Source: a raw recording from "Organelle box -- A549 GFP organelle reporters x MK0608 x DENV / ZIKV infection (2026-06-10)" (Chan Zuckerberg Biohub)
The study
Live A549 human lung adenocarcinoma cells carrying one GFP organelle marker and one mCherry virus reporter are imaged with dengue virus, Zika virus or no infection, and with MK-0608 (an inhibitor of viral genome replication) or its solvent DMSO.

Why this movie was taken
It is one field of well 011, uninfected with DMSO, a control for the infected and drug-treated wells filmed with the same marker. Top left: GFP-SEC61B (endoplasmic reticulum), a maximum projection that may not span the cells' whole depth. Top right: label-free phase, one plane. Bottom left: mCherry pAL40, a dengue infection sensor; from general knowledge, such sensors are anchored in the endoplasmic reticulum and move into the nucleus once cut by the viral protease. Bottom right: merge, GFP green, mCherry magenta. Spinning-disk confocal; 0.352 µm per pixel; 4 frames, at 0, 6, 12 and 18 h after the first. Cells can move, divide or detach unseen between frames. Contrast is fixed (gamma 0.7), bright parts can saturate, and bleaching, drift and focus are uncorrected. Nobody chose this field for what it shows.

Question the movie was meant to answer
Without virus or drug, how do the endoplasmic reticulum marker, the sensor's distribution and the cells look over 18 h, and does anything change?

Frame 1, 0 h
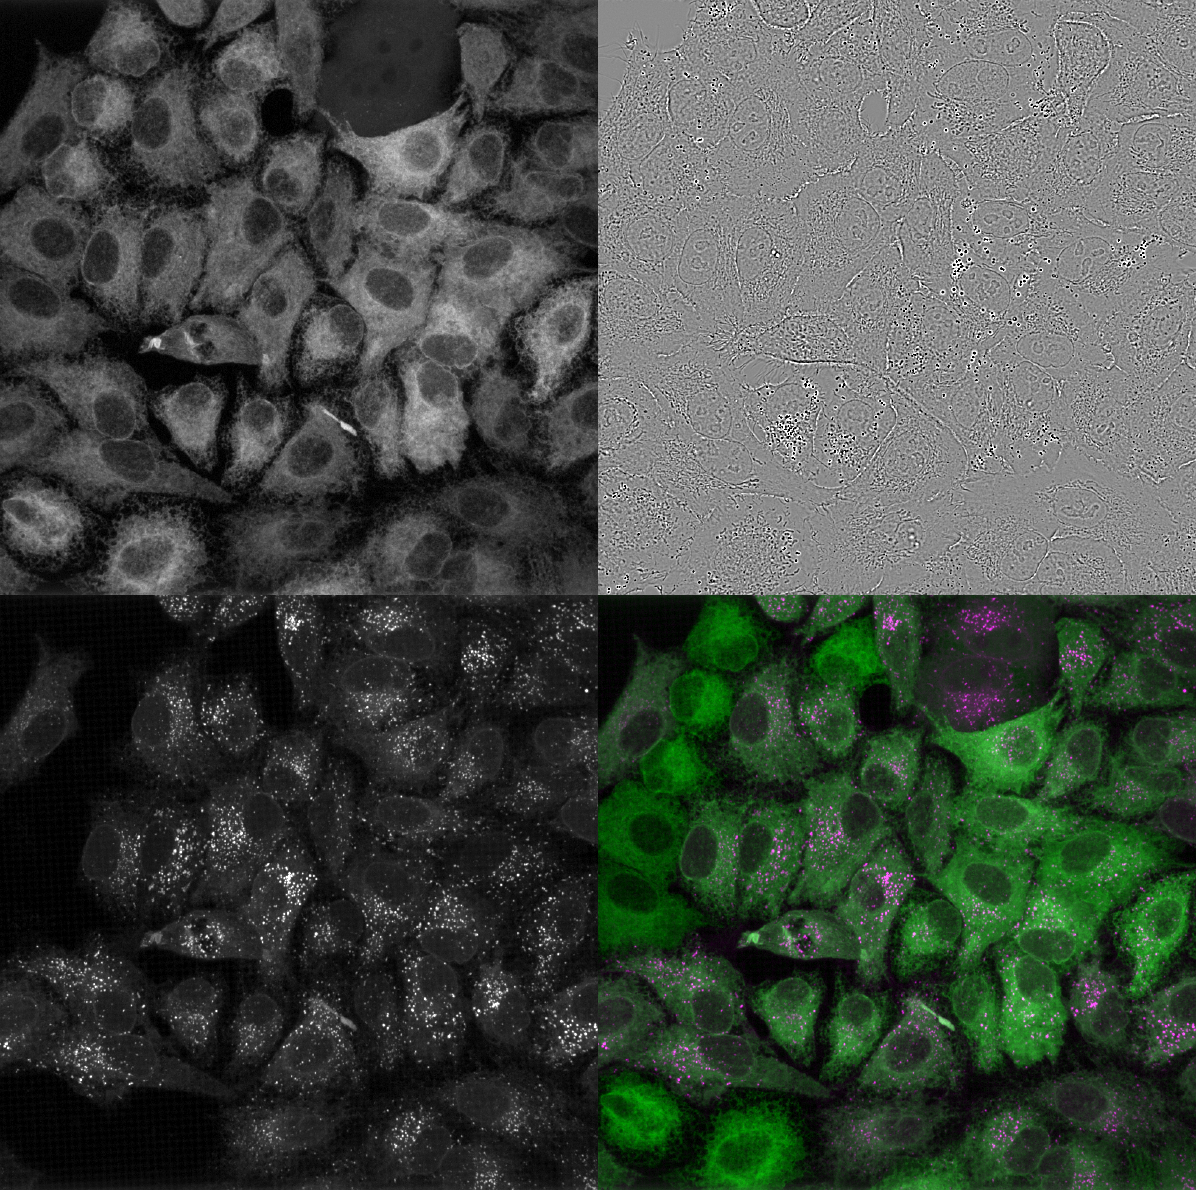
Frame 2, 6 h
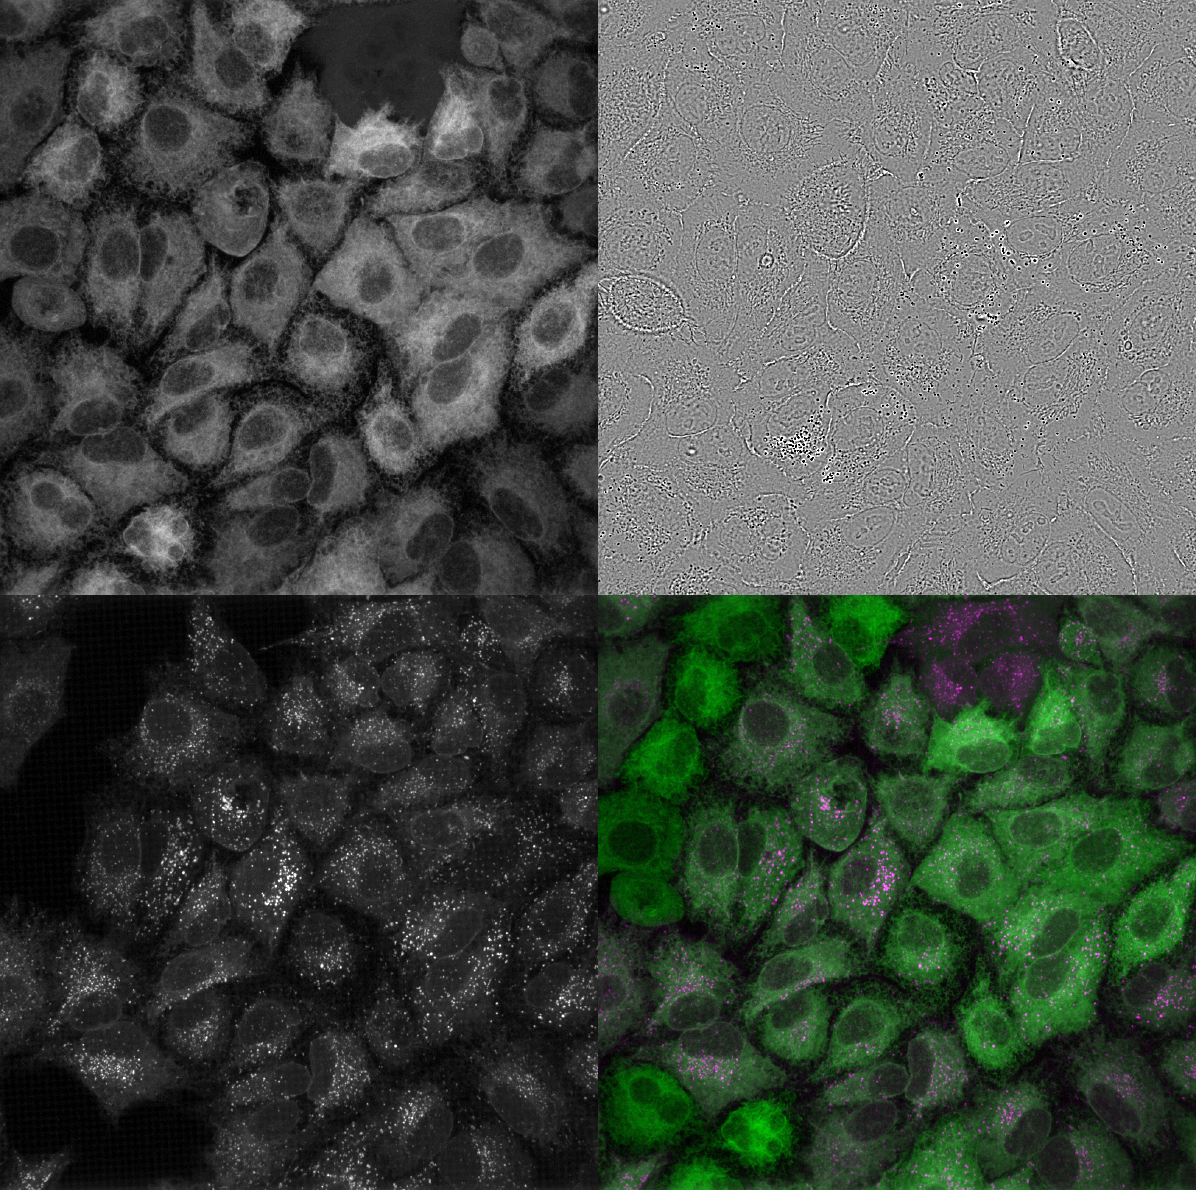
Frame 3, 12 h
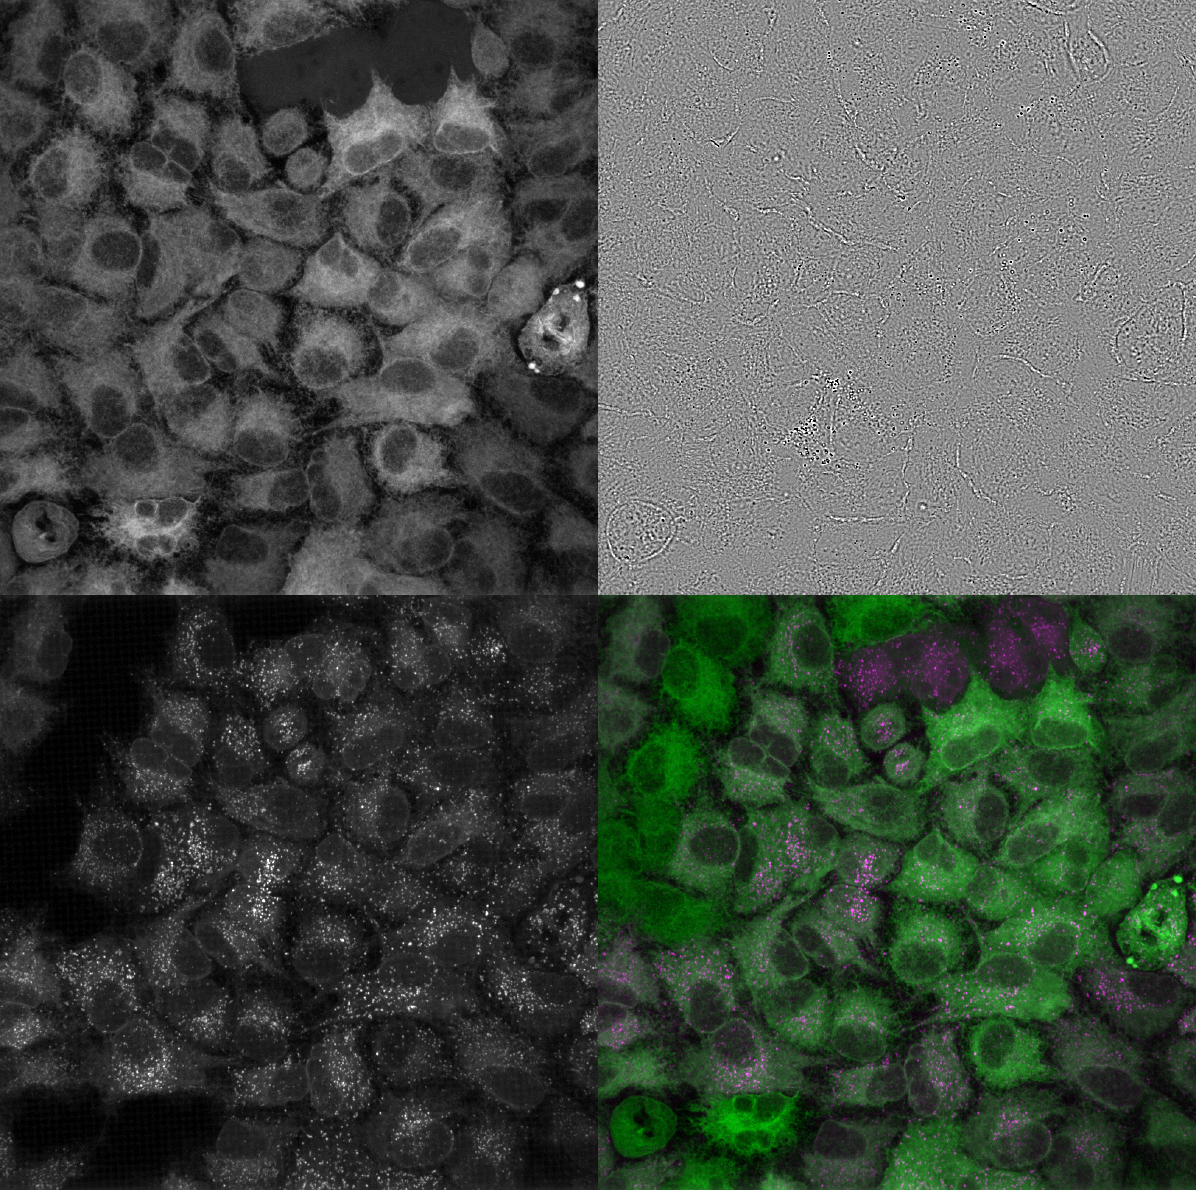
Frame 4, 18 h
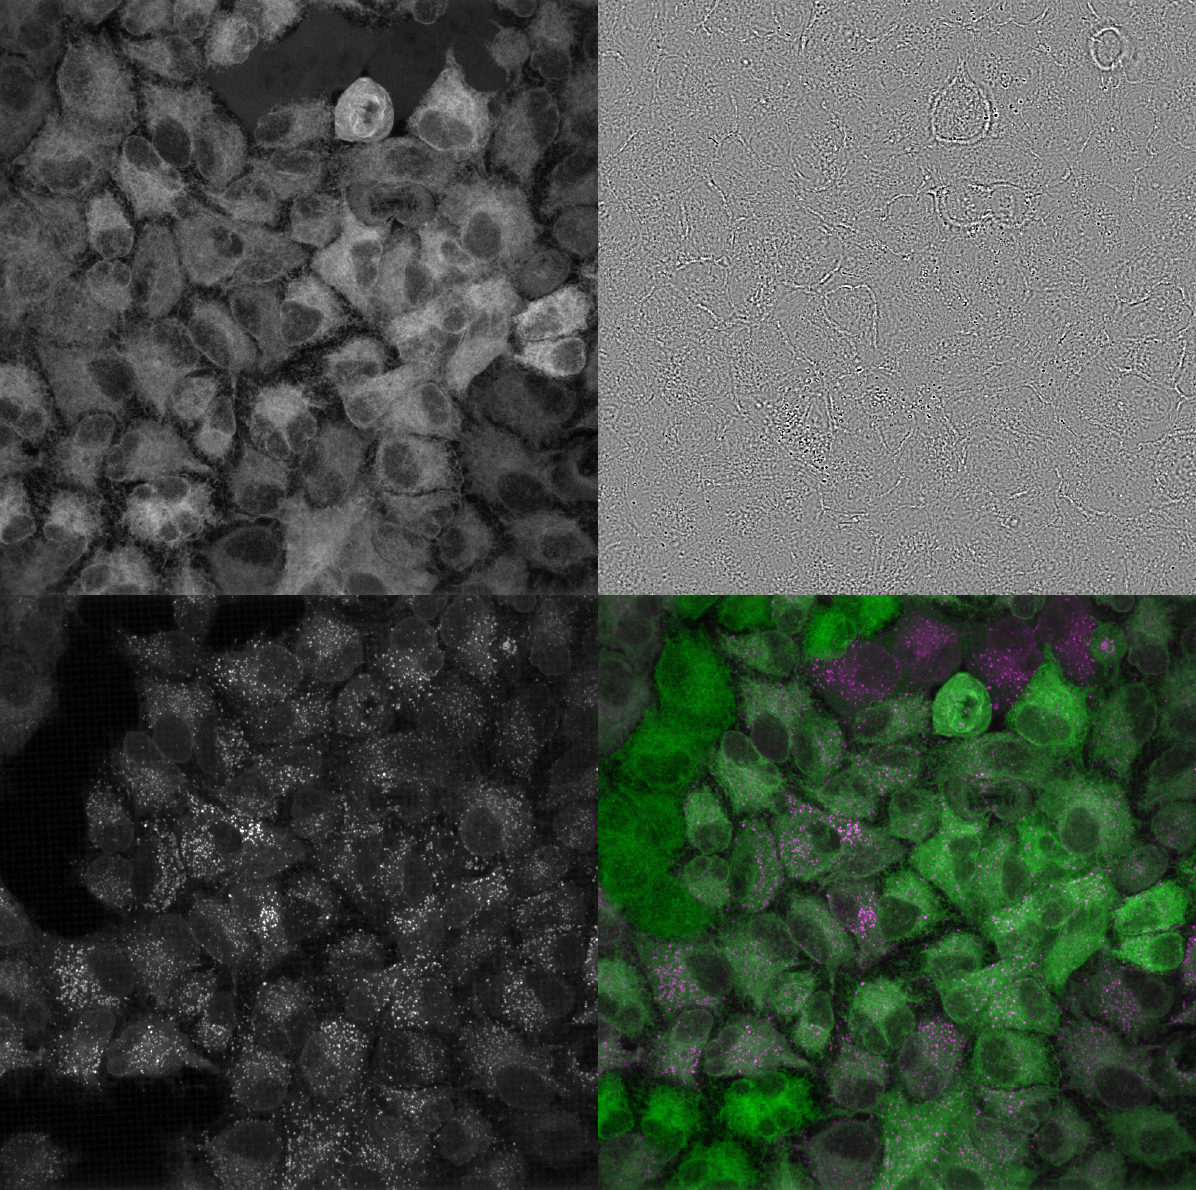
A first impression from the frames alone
Multi-compartment nucleus may arise during the movie from a single large nucleus, without the cell separating. The frames show a bright, sensor-free cell at almost this position at 0 h, with what looks like one large nucleus. At 6 h a brighter, compact cell there has a lobed nucleus. At 12 and 18 h several separately rimmed compartments ring a bright ER centre. The notes follow this cell only from 6 h. If the 0 h cell is the same one, the change falls between 0 and 6 h and leaves one cell rather than two. Inference: mitotic exit without division, failed cytokinesis, fusion of daughters, or lobing around a centrosome cluster. The ring of compartments around dense ER fits micronucleation or lobing around a centre better than simple binucleation. The cell has no visible sensor, so sensor expression is unlikely to be the cause.

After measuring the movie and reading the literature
One nucleus, then several lobes: division not excluded
In an uninfected lung cancer cell culture, a cell with several nuclear lobes around bright membranes sits where a cell with one large nucleus was six hours before, but whether it is the same undivided cell, one of its daughters or another cell cannot be told from these frames.

The test this claim needs, following one cell between 0 and 6 h, cannot be run: there are no intermediate frames, no z-stack and no DNA label. The substitute, a GFP budget, did not decide. So the shape is seen, in one cell of this movie; its lineage and mechanism are untested.

At 0 h a sensor-free cell at the bottom edge has one smooth oval nuclear void of about 222 µm2. At 6 h a smaller, brighter sensor-free cell close by has a notched compartment and two small ones around dense ER. At 12 and 18 h four rimmed compartments persist; summed areas are 167, 193 and 201 µm2, hand-fitted. Drift of at most about 9 pixels does not explain this. The maximum projection could hide rims at 0 h, or make linked lobes look separate, so 'compartments' are apparent. The field edge and 6 h sampling could create a false lineage. The sensor is at background, so it is unlikely to cause the shape.

'One cell rather than two' is not established. Another bright sensor-free cell lies at the bottom edge at 6 h, about 28 µm away, where signal was low at 0 h. It may be a sister, the displaced 0 h cell, or a cell formerly below the frame. The target's compaction and later spreading resemble two compact cells that replace one bright cell at the top over the same interval. Against division, the target keeps 0.72-0.85 of the 0 h GFP and returns to 0.94-1.02 at 12 h, above the 0.41-0.63 of that pair; the edge cut inflates these ratios, and a cell taken as undivided varies from 0.46 to 0.91. Nuclear area also falls only to 75%. I put division with a lobed daughter at 42%, mitosis without separation 25%, neighbour exchange 15%, interphase lobing 15%.

The shape is not special to this cell. All 4 other uninfected movies opened have lobed or multi-compartment nuclei round dense ER, and all 3 DMSO ones have them at 0 h. These were hand-picked, not counted. One of the 4, field 002001, repeats the apparent sequence, again with a new bright cell beside it. In field 000000 a lobed nucleus is followed by a smooth one, identity unproven.

No paper comes with the record and none was found. The nearest opened work, PMC2851613, follows micronuclei, buds and multinucleated cells after abnormal mitosis in stressed HeLa cells; lobulated G1 nuclei and GFP-Sec61beta imaging of micronucleus formation are also in print. What is left is an undrugged A549 example of a known abnormality, with unresolved lineage: low interest.

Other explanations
1. Mitosis without cell separation (slippage, failed cytokinesis, multipolar exit), about 25%. For: the target's GFP and nuclear area nearly return to the 0 h values by 12-18 h; compartments persist 12 h in one cell body. Against: the cell is smaller at 6 h and a candidate sister exists.
2. Neighbour exchange or an unseen cell, about 15%. For: field edge, 6 h gaps, left 0 h cell with an ill-resolved nucleus. Against: the left cell would have to move about 41 µm and the 6 h binucleate left cell would need an off-frame origin.
3. Interphase lobing round an ER/centrosome hub, about 15%. For: lobes ring dense ER and lobed nuclei occur in 4 of 4 other movies; in field 000000 a lobed nucleus at 6 h is followed at that place by a smooth one at 12 h (identity unproven). Against: several compartments look separately rimmed; compaction and brightening resemble recent daughters. No centrosome or tubulin label.
4. Daughter fusion, or a 0 h void that is a projection of overlapping compartments, about 3%. For: the void is blurred and uneven. Against: no internal rims seen at 0 h.

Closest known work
Nearest: PMC2851613 (opened, passages). HeLa H2B-GFP time-lapse: micronuclei form just after mitosis, buds after mitosis or in interphase, multinucleated cells after multipolar mitosis. Same kinds of outcome; differs in hydroxyurea stress, HeLa and a DNA label.
PMC4350100 (opened, passages): lobulated nuclei in G1 after YB-1 knockdown, with faulty envelope reassembly and microtubules involved. Similar shape; differs in knockdown and HeLa.
PMC9066052 (opened, passages): live spinning-disk GFP-Sec61beta with missegregation and micronuclei. Same marker; induced misalignment, RPE-1/DLD-1.
PMC9957731 (opened, passages): restitution multipolar endomitosis with nuclear fragmentation in polyploid giant cancer cells. Resembles rival 1; other cells and labels.
PMC13325660 (opened, passages): spontaneous multipolar mitosis, about 1-2% in MCF10A.
PMC6199859 (abstract only): staurosporine makes A549 polyploid and polynucleated.
Left as new: at most an undrugged A549 example with an ER marker, with its lineage unresolved.

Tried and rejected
Seeing below the bottom edge: only the right edge overlaps an opened field (000000, match 0.87), which does not cover the target; best bottom match 0.71, not accepted. The intended positive control scored only 0.525, so the negative matches carry little weight.
GFP budget: run in a check and indecisive. It works on the top pair (sum 1.00-1.04), but the left pair's sum runs from 0.97 to 1.52 with threshold, and a cell taken as undivided drops to 0.46-0.91, so it cannot separate division from ordinary change. My first report wrongly said the budget had failed only for the mitotic left cell.
Sphere-equivalent volume: rejected as evidence.
Phase did not resolve the 0 h nucleus.
Not possible here: z-stack, DNA or tubulin label, intermediate frames, the field below. Not done: a frequency count, infected wells.

